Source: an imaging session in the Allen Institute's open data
# The neuron that fired less when it was paid to fire

For about 25 minutes, a mouse could earn water by making one neuron in its motor cortex fire. The neuron fired less instead. It gave 5.8 bursts of activity a minute while the mouse rested beforehand and 3.6 during the task. Once the task was over and firing earned nothing, it gave 9.3. The mouse was rewarded on only 17 of 94 trials and did not improve.

One session cannot say why learning failed, but it shows the background against which learning has to work. In this patch of cortex, starting a task changed which neurons were active. Some cells switched on for a minute at a time, with little regard to the trials. And each drink brought several seconds in which bursts almost stopped.

## The circuit and the task

Layer 2/3 of the primary motor cortex is a sheet of interconnected excitatory neurons, held in check by local inhibitory cells. It combines sensory and frontal input and passes the result to deeper neurons that command movement. A brain-computer interface bypasses that output. One cell, the conditioned neuron, is connected directly to a machine, and the brain has to discover which of its many activity patterns now brings reward.

Usually it does. In a study of this task, mice raised their success rate within tens of trials. The conditioned neuron's response roughly doubled by trial 40, while most surrounding cells changed little (Daie and colleagues, 2026, bioRxiv preprint).

Here the animal was a head-fixed female, eight months old, whose excitatory neurons made the calcium indicator jGCaMP8s and so brightened when they fired. A two-photon microscope followed 22 hand-picked cells, 125 micrometres deep in a field about 0.8 mm wide, 19 times a second. After a tone, the mouse had ten seconds in which the conditioned neuron's brightness drove a water spout towards its mouth. Eleven steps earned a drink, released by the next lick. The rig's log also schedules a period of blue light, typically 2.5 seconds, at the end of each trial. It may have been only a visible control flash: no light-sensitive protein is documented in this mouse, although it had an injection of unlisted contents.

The recording covers 3.6 minutes of rest, two task runs of 11 and 9 minutes, and 6.5 more minutes of rest. Thirteen trials between the runs have no neural traces. The mouse's earlier training is unknown.

Below, a burst means a calcium transient that rises by at least 45% of the cell's baseline brightness, probably a cluster of several spikes. Other changes in brightness are given in percentage points of that baseline, uncorrected for brain movement or background glow.

## The conditioned neuron preferred rest

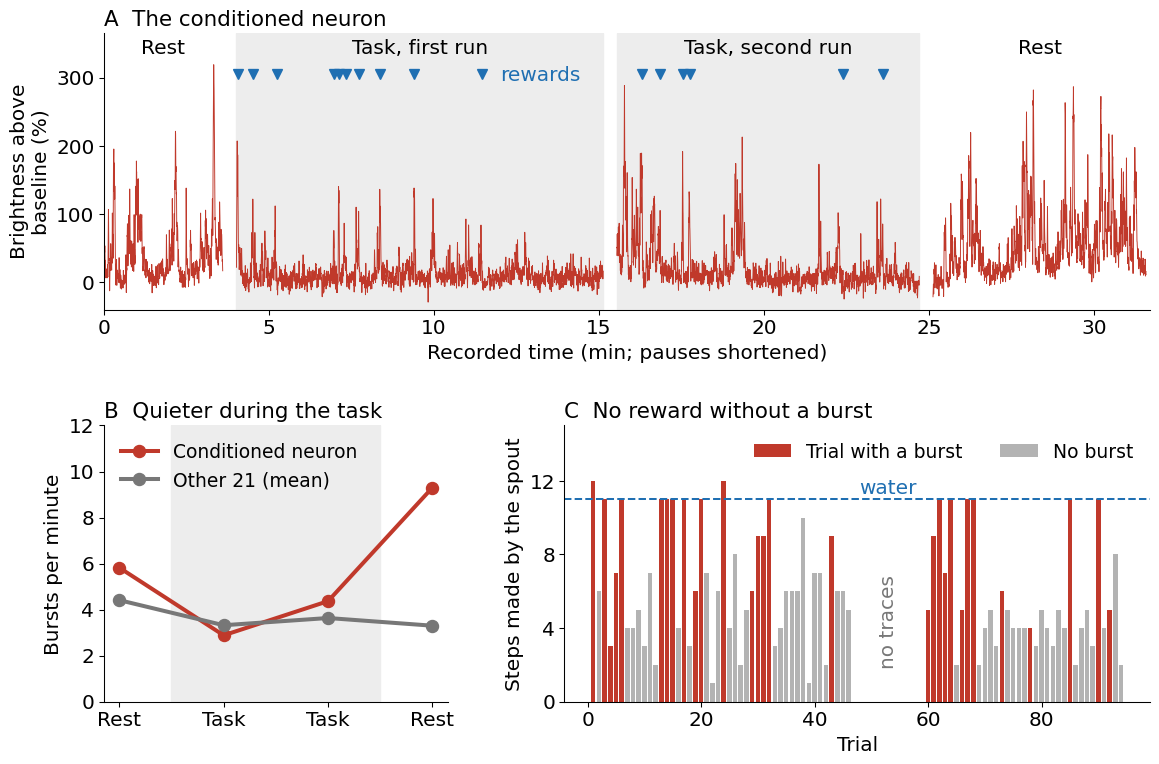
The conditioned neuron gave 8.1 bursts a minute across the two rest periods, more than twice its task rate (panels A and B; p = 0.04, allowing for its slow swings). The final rest is the better evidence, because the cell was chosen during the first. Even in the task it was about as active as the average cell. It faded within each run, from 3.4 to 2.3 bursts a minute between the halves of the first and from 6.3 to 2.4 in the second. Its typical burst stayed much the same, 70 to 80% above the surrounding trace and about 1.1 seconds wide. What changed was how often bursts came.

The mouse won 8 of its first 20 trials and 2 of its last 20, although the downward trend over all trials was not significant (p = 0.09). The experimenter adjusted the spout's sensitivity several times, lowering it for most of the second run, so the cell's own rate is the better evidence that no learning took hold during the task.

The neuron did not time its bursts usefully either. It had no detectable response to the start of a trial. Only 31 of its 72 task bursts (43%) fell in the periods when they could move the spout, which filled 61% of the time. Some of that shortfall is built in, because a new trial waited for the cell to fall quiet.

Bleaching cannot explain a decline that reverses. The cell's baseline was 5 to 9% dimmer in the task, but rest still yielded 6.1 bursts a minute when its bursts were required to be a third larger. Nor does fidgeting explain it. The brain moved about twice as much during the task, yet the neuron was busier at rest whether still or restless moments were compared.

One explanation is that the cell draws its input from a network that is more active outside the task, though the blue light on every trial could also have played a part. A neuron that looks promising at rest can then be a poor one to work with. The final rest was busier than the first, but several other cells changed as much between the two, so this need not be a delayed effect of conditioning.

## Bursts earned the water, but noise also moved the spout

The link from neuron to reward worked. Steps of the spout followed this cell's activity within a few tenths of a second, and tracked it far more closely than they tracked any other cell. All 16 rewarded trials with traces contained one or two bursts. Of the 30 trials with a burst, 16 were rewarded, and of the 51 without one, none was (panel C).

Yet the spout moved on every one of those 51 trials, by a median of 4 of the 11 steps and once by 10. The cell was dim, and its measured brightness flickered from frame to frame by about 22% of baseline. The level that started the spout lay only 43 to 76% above baseline. In all, 54% of steps came while the cell's brightness, averaged over a second, was within 25% of baseline. Noise, perhaps helped by small spike events, was probably supplying much of the feedback.

The other cells did not brighten as a group before a success. They stood 17% above baseline, against 18% over the task as a whole. Their pattern did distinguish the last seconds of hits from those of misses with 74% accuracy, perhaps because they sensed the approaching spout. The conditioned neuron alone gave 86%.

The mouse therefore received fewer than one reward a minute, and about half of the spout's movements said little about its neuron. It is a reasonable guess that this made the rule hard to find.

## The task changed which cells were active

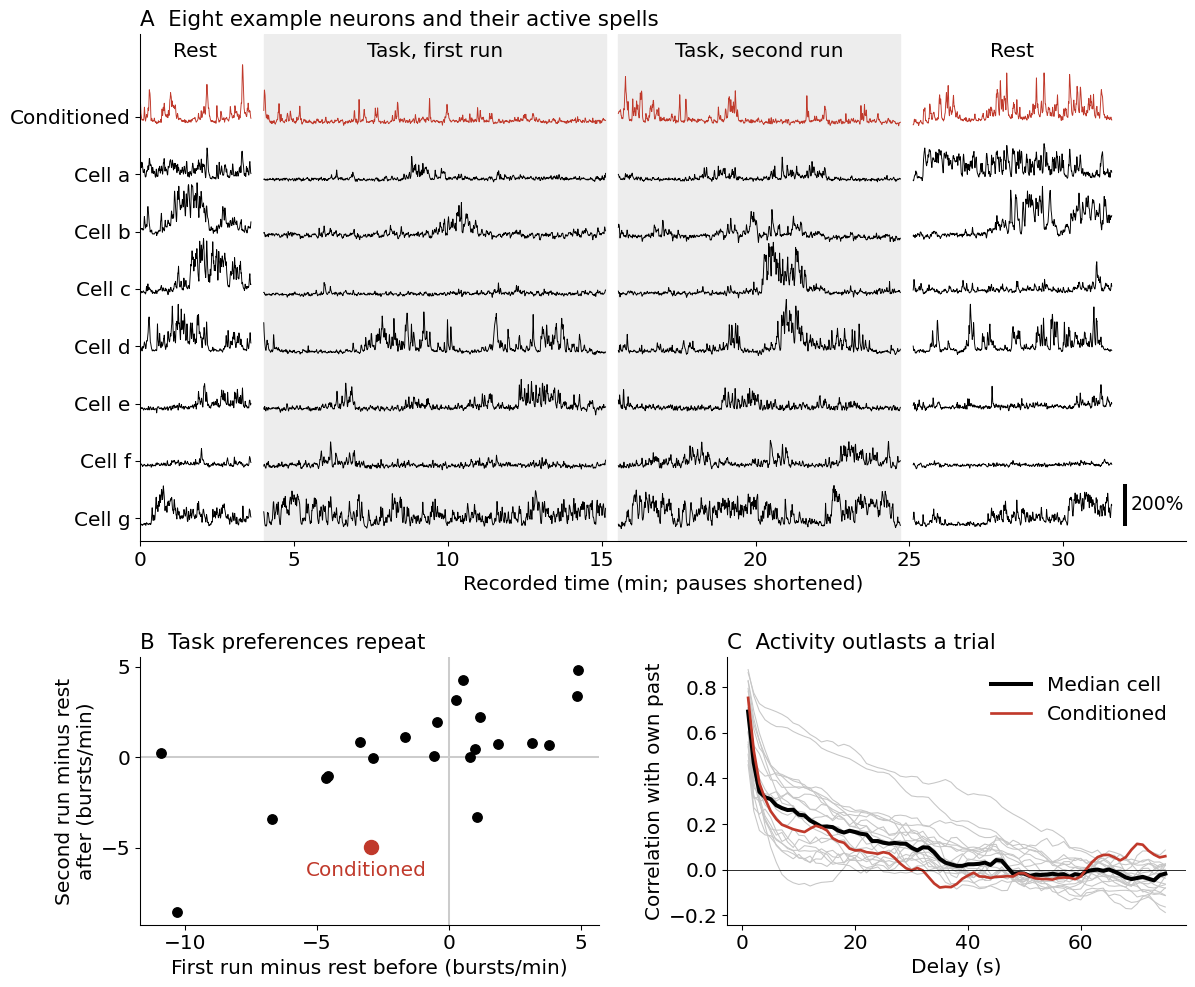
The conditioned neuron was not alone in preferring rest. Cell a in the figure gave 11.6 bursts a minute in both rest periods and 2.1 during the task. It was also the conditioned neuron's closest partner from second to second, with a correlation of 0.32 that arose mostly at rest. Other cells went the opposite way: one rose from 0.6 bursts a minute at rest to 4.8 in the task.

These preferences repeated. A cell's change from the first rest to the first run predicted the difference between the second run and the final rest (panel B; correlation 0.64 across 22 cells, p = 0.001). The agreement was weaker, 0.4 to 0.5, for mean brightness.

Gains and losses of bursts roughly cancelled. The other 21 cells averaged 4.4, 3.3, 3.6 and 3.3 bursts a minute over the four periods. Their mean brightness, however, fell from 29% above baseline at rest to 18% in the task, and 18 of all 22 cells were dimmer.

Ten seconds of activity was enough to tell task from rest. A readout built on one half of the session and tested on the other was right 58% of the time with one randomly chosen cell, 72% with eight and 86% with all 22, where guessing gives 50%. The cells' average brightness did as well alone, and so did their pattern with that average removed.

The task thus brought both a general dimming and a redistribution of bursts. The opposite changes suggest that engagement, or the posture that goes with it, shifts the balance among inputs that reach different neurons. Arousal and posture were not measured, and with only two rests and two runs their roles cannot be separated.

## Some neurons stayed on for a minute at a time

Activity was sparse even among these selected cells. They produced 2,407 bursts in 30 minutes. The median cell gave 3.3 a minute, with a range of 0.7 to 11. The median burst rose by 66% of baseline and was 1.1 seconds wide at half height, and one in a hundred exceeded about 190%. At an average moment only 2.4 of the 22 cells were more than 50% above their quiet level.

More surprising was how long a cell could stay switched on. Cell c gave eight bursts in the entire first run and four in the opening 4.6 minutes of the second. It then gave 26 in 90 seconds, holding its brightness at more than double its quiet level through about six trials. In the remaining three minutes it gave two.

Fourteen cells had at least one such spell, meaning half a minute or more during which their running average stayed 40% above their quiet level. Most rises were briefer, but the 44 that qualified had a median length of 58 seconds, and the longest lasted 156. Leaving out the busiest cell, there were 34, about twice the number expected if the same activity were scattered in five-second pieces.

Most cells were less dramatic than cell c. In the median cell, one burst raised the chance of another 10 to 30 seconds later by only about 30%. Its brightness correlated with its own past at 0.24 after ten seconds and 0.10 after thirty, and not at all after a minute (panel C). Even so, this carried activity across trials. In 20 of 22 cells, the level on one trial significantly predicted the level on the next (median correlation 0.32).

The spells did not sweep the population. The median pair of cells had a correlation of 0.04, though one pair reached 0.66 and cell d joined in cell c's long spell. All the other cells together predicted only 9% of a typical cell's second-to-second variation, and about as little over half a minute. Brain movement predicted 1%. That argues against shifting focus or a shared background glow as the source. The spells also last far longer than the indicator's response to a burst.

In mouse prefrontal cortex, very slow changes in firing largely follow arousal, and many neurons move against the population (Okun and colleagues, 2019, Cerebral Cortex). Here a single shared arousal signal seems insufficient. The cells may belong to different assemblies whose other members mostly went unrecorded, each tied to a posture or internal state. Slow changes in their own excitability are another possibility. Either way, what these neurons did on a trial depended partly on a state that was in place before the tone.

## Drinking nearly stopped the bursts

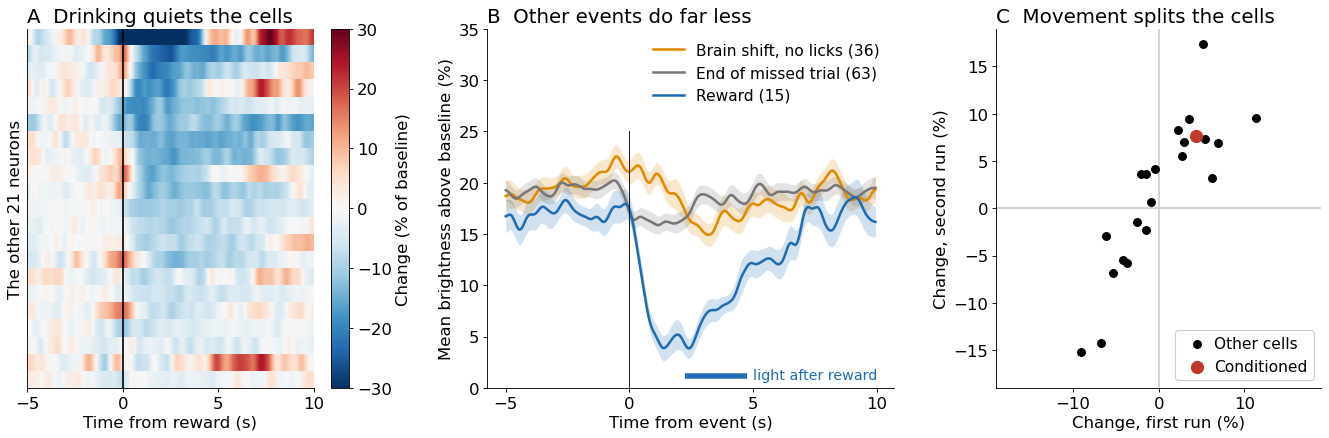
The strongest shared event was a fall. When the mouse received water, the other 21 cells dropped from an average of 17% above baseline to 5% (panels A and B). The population fell after all 15 rewards that had enough recording beforehand to compare. Twenty of the 21 cells dimmed on average, 11 of them significantly, and none was significantly excited.

Between half a second and three seconds after the rewards, these cells gave 10 bursts in total where 48 were expected, a loss of about 80% (p < 0.001). The fall in brightness was half complete in about 0.6 seconds and had half recovered by about 4.6. That roughly matches the first bout of licking, which ran at seven licks a second for a median of 3.7 seconds.

Licking shifted the brain by about 2.5 micrometres, which can make cells look dimmer. But 36 shifts without recorded licks held it about 3 micrometres out of place over the same interval. They lowered brightness by only 1 point, against 12 after reward, and cost no bursts. The blue light came too late to start the fall, 2.2 seconds after reward, though it overlapped the recovery. Some of the dimming probably belongs to the surrounding mesh of axons and dendrites, but the missing bursts point to the cells themselves.

The lull was a pause more than a reset. The pattern of active cells before a reward resembled the pattern some ten seconds afterwards about as well as it did across a miss (correlations of 0.35 and 0.43, not significantly different).

In monkeys, some motor cortex neurons fire more after unrewarded than after rewarded trials, independently of consumption (Ramkumar and colleagues, 2016, PLoS One). In mice that learned this task, however, population activity stayed high after reward (Daie and colleagues), so this mouse or these hand-picked cells may be atypical. This session cannot separate reward from the act of drinking, and two bouts of licking without water were also followed by dimming. A plausible account is that these cells serve body movements that stop while the mouse drinks, so that they lose their drive or are inhibited. Whether the pause helps or hinders learning is unknown.

## Movement divided the cells, and trial events barely reached them

The 83 movements without licking, inferred from sudden shifts of the brain, had a different effect. The population brightened briefly and then dipped slightly. Within that average, eight cells rose significantly and six fell, by up to about 12 points. All 14 kept their direction from one run to the next (panel C; correlation 0.85 across all cells). The rising cells gave about 60% more bursts, so their response is probably firing. Some of the falls could be cells sliding relative to the measuring window.

The conditioned neuron brightened by about 6 points with movement but gave no extra bursts (8 against 9 expected). A mouse that can make its conditioned neuron burst by fidgeting has an easy solution to the task, and this mouse apparently lacked one.

The start of a trial, with its tone and retreating spout, raised the population by just 2 points, and only one cell responded reliably on its own. The end of a missed trial, when the blue light was scheduled, lowered brightness by 3 points for about the length of the light. Eight cells dimmed significantly, but the burst rate did not change (3.6 a minute against 3.7). This dip may reflect a small loss of background input, or an optical effect.

The number of cells needed for a readout reflects these differences. From one second of activity in a run it had not seen, a readout recognised drinking with 69% accuracy from one cell, 81% from five and 87% from 21. Telling movement from stillness reached only 57%, 64% and 71%. Most cells carried the drinking signal, whereas movement was written in a subset, with mixed signs.

## A drink marked the next trial but did not measurably help it

The next tone came about seven seconds after a reward. By then average activity had largely recovered, but its distribution across cells differed from that after a miss (p < 0.001). In the first two seconds of the new trial, two cells were reliably about 15 points brighter and one was 10 points dimmer. The overall difference survived allowance for brain position and for each cell's level on the previous trial. It agreed only modestly between the two runs (correlation 0.33), and that agreement was gone later in the trial. It could be a brief memory of the outcome, but the after-effects of drinking are a simpler account: after 12 of 16 rewards, the mouse was still licking within two seconds of the tone.

The conditioned neuron showed no such effect, and neither did performance. The mouse succeeded on 3 of 16 trials that followed a reward and on 12 of 63 that followed a miss, 19% in both cases, though so few trials could hide a modest benefit. Activity just before the tone did not reliably predict success either.

In this one mouse, then, drinking plainly reached the circuit. It hushed most recorded cells and left a mark on the next trial. What 17 drinks did not do was make the one relevant neuron fire more during the task. The session suggests a test for others like it: a neuron's activity while the animal is working should predict whether it can be conditioned better than its activity at rest does.

